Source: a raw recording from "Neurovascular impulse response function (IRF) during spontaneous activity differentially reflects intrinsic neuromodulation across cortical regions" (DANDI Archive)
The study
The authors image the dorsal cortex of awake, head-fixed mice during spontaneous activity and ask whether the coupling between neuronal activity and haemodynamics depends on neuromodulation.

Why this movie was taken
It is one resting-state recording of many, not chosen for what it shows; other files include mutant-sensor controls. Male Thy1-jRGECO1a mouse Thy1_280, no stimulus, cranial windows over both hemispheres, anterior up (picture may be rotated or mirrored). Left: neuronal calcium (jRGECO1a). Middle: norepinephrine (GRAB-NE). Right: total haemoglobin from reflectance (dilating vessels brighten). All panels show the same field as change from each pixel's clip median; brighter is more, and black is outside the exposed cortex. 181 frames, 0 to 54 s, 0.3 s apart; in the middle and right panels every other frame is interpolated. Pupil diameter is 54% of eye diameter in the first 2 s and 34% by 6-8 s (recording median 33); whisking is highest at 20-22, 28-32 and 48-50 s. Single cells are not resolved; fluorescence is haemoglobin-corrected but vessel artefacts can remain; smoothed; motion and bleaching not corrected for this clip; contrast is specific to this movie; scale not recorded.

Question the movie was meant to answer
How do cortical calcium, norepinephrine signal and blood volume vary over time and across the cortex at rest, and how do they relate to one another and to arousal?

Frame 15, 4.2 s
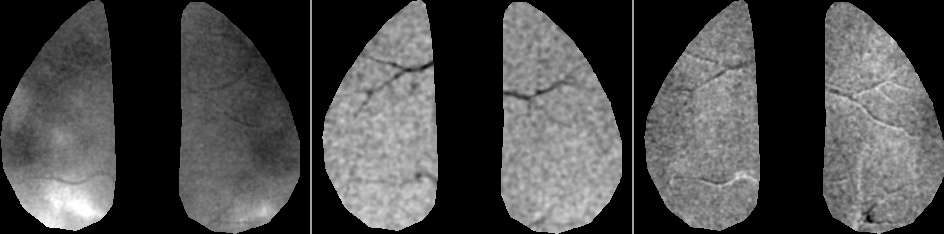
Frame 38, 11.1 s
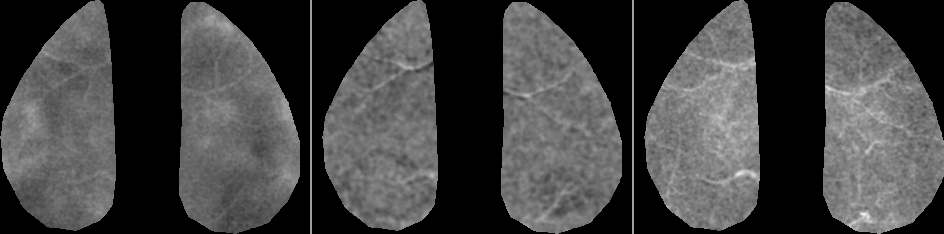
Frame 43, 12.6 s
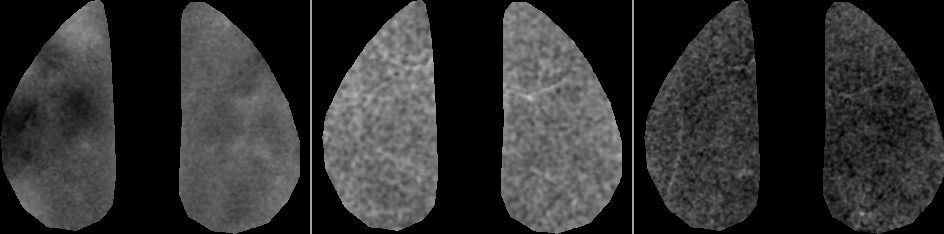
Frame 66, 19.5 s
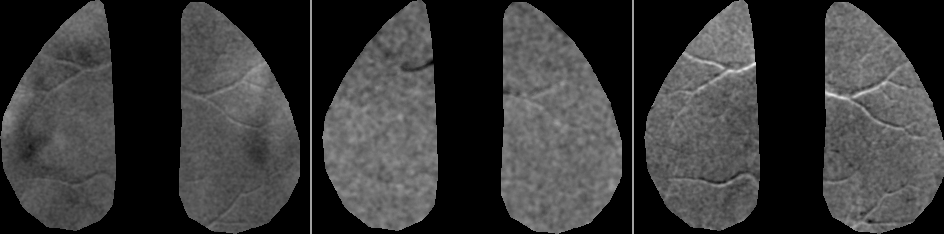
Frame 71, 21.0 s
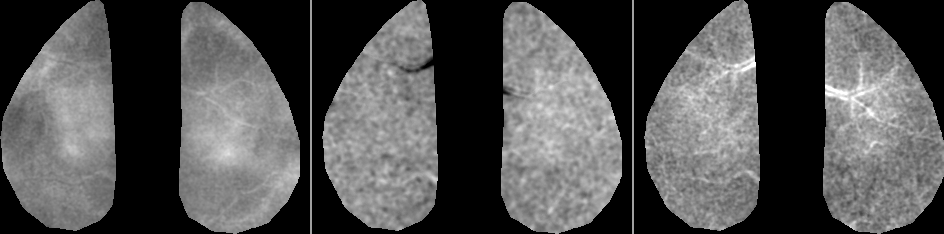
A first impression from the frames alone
Similar posterior bursts on the two sides get very unequal blood volume responses, with the same side favoured three times. Frames: posterior calcium bursts near 4.2-4.8, 24.3-25.8 and 44.1 s are each followed 1-2 s later by blood volume and vessel filling in the posterior cortex of the same hemisphere (6.0, 26.1, 46.2 s). The opposite side gains little, although at 4.5-4.8 s it reached a similar calcium peak (notes: about 2.3 against 0.5 uM). Established: local activity dilates arterioles, and duration matters. Inference: duration alone may not explain a bias that stays on one side. Local arteriolar supply, interneuron recruitment, depth of firing or window quality could set a different gain in each hemisphere.

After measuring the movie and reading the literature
Uneven blood response mostly follows uneven neural bursts
Three times in 54 seconds the back of one half of a resting mouse's cortex filled with more blood than the other half, but its nerve-cell activity was also stronger and more widespread each time, and in another recording of the same mouse the preference reversed for one event.

The tests this claim needs most could not be run: full 10-minute recordings at 10 Hz, mapped visual areas, and equal drive to each side. What follows rests on three events in one 54 s clip, with two other calcium movies as checks.

In 3 of 3 events the posterior cortex of picture-left fills with blood about 1-2 s after a calcium burst while the right changes less. That is real: left HbT peaks at 2.50, 1.29 and 1.76 uM, right at 0.97, about -0.5 and 0.42.

The premise of similar bursts fails. Left calcium was larger in 3 of 3; the right carried 0.69, 0.16 and 0.08 of its integral and far less area. Peaks were comparable in 1 of 3, in a small spot near the right edge. When both sides' calcium is given free weights, the left-right HbT difference is fitted by +0.65 and -0.65 (r 0.82), and left calcium alone does worse (r 0.46). Equal coupling to unequal load is therefore a fair first account.

It is not complete. In event 1 a shared gain explains only 44-60% of the HbT difference, and it over-predicts event 3. At matched integrated calcium in event 1, left HbT is about 1.3-1.9 times right. With same-side anterior cortex subtracted, event 1 drive is not smaller on the right, and gain is 0.56 left, 0.32 right with an interval above zero; unsubtracted, the interval includes zero. A large shared component, known in mouse visual cortex (PMC4922613), makes the answer depend on the reference.

A fixed side bias finds no consistent support. In the same mouse's other recording raw gain is 0.51 left, 0.62 right, and a burst at 38.4 s favoured the right, including at matched calcium (2.05 v 0.56 uM). Against that, a far-lateral ROI there and raw gains in a second mouse lean left. The right window is not poor: noise is equal and shared rises are as large or larger at 3 of 4 times.

Could processing cause it? Display clipping under-reads left calcium; 0.3 s sampling can miss brief right bursts; alternate HbT frames are interpolated; per-pixel median subtraction removes baselines; the mask may cut the right focus. These could create part of the residue, not the visible left vessel filling.

Unequal activity, time and area are the likely main cause (about 70%, inference). Cause of the residue (pooling, background or gain) is untested. Nearest opened paper: PMC6510533, less bilateral activity in monocular V1. The record is silent on it; the paper was not found.

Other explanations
(1) Momentary gain difference between sides (arteriole territory, interneuron share, depth). For: event 1 residual. Against: free weights equal; the matched-calcium bias reverses in the same mouse's other recording. About 25% as a sizeable contributor; about 5% as a fixed trait of this mouse.
(2) Supralinear or spatially pooled coupling: the side with the wider burst dilates more even at matched local calcium. For: the favoured side at matched calcium was the one with the larger burst, left in event 1, right at 38.4 s of rec_16137770. Against: pooling calcium over 2-45 px did not improve fits; event 3 is over-predicted on the left-right difference only in a model with one gain, not a clean test. About 35% as a contributor.
(3) Slow or shared HbT fluctuation masks the right response. For: right HbT dips and recovers in event 1 (0.59, 0.10, 0.97 uM), event 2 begins at a low of -1.7; gain estimates change with the reference. Against: left rises cleanly. About 30% as a contributor.
(4) Poor right window or weak right vessels. Against: equal noise, shared rises as large or larger in 3 of 4 times sampled, strong right filling in rec_16137770. About 5%.
(5) Haemoglobin-correction leakage into calcium. Against: the bursts precede HbT by about 1-2 s and have no vessel shape. About 3%.

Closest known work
Nearest opened: PMC6510533 (passages): ongoing mouse cortical activity is largely bilateral, less so in monocular V1. Same: left-right inequality of posterior activity. Differs: no blood volume. Left as new: only the event 1 residual, one event.
PMC4922613 (opened in passages): visual cortex haemodynamics are a local plus a large pupil-linked global component. Same: why the gain estimate depends on background removal. Differs: no calcium or left-right gain.
PMC7758068 (opened in passages): longer whisking bouts bring larger neural increases, measured with blood volume in both hemispheres. Same: duration. Differs: whisker cortex, LFP.
PMC11177117 (opened in passages): similar two-fluorescence, two-reflectance system with haemoglobin estimated per pixel from its temporal mean. Differs: methods paper.
PMC9235295 (not opened; abstract): blood signals in awake mice predicted by firing smoothed over about 3 s. Same: integrated activity counts. Differs: ultrasound.
PMC10592480 (not opened; abstract): simultaneous neuronal and haemodynamic wide-field mapping.

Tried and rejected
Gain fitted outside the three events: near zero on both sides (r 0.01-0.23), uninformative. Event-wise gain ratios for events 2 and 3: right calcium integrals near zero, so unusable. Pooling calcium 2-45 px: gap narrows from 0.24/0.17 to 0.17/0.15 but fits are weak, r under 0.4. Mirrored ROIs on three midlines: event 1 calcium 0.44-0.51, HbT peak 0.47-0.52. 28 s event in rec_16137770: HbT per calcium R 2.00, L 0.64, right integral small, not used. Not run: full 10-minute recordings at 10 Hz, mapped visual areas, equal stimulation of each side, unclipped data, eye movements.

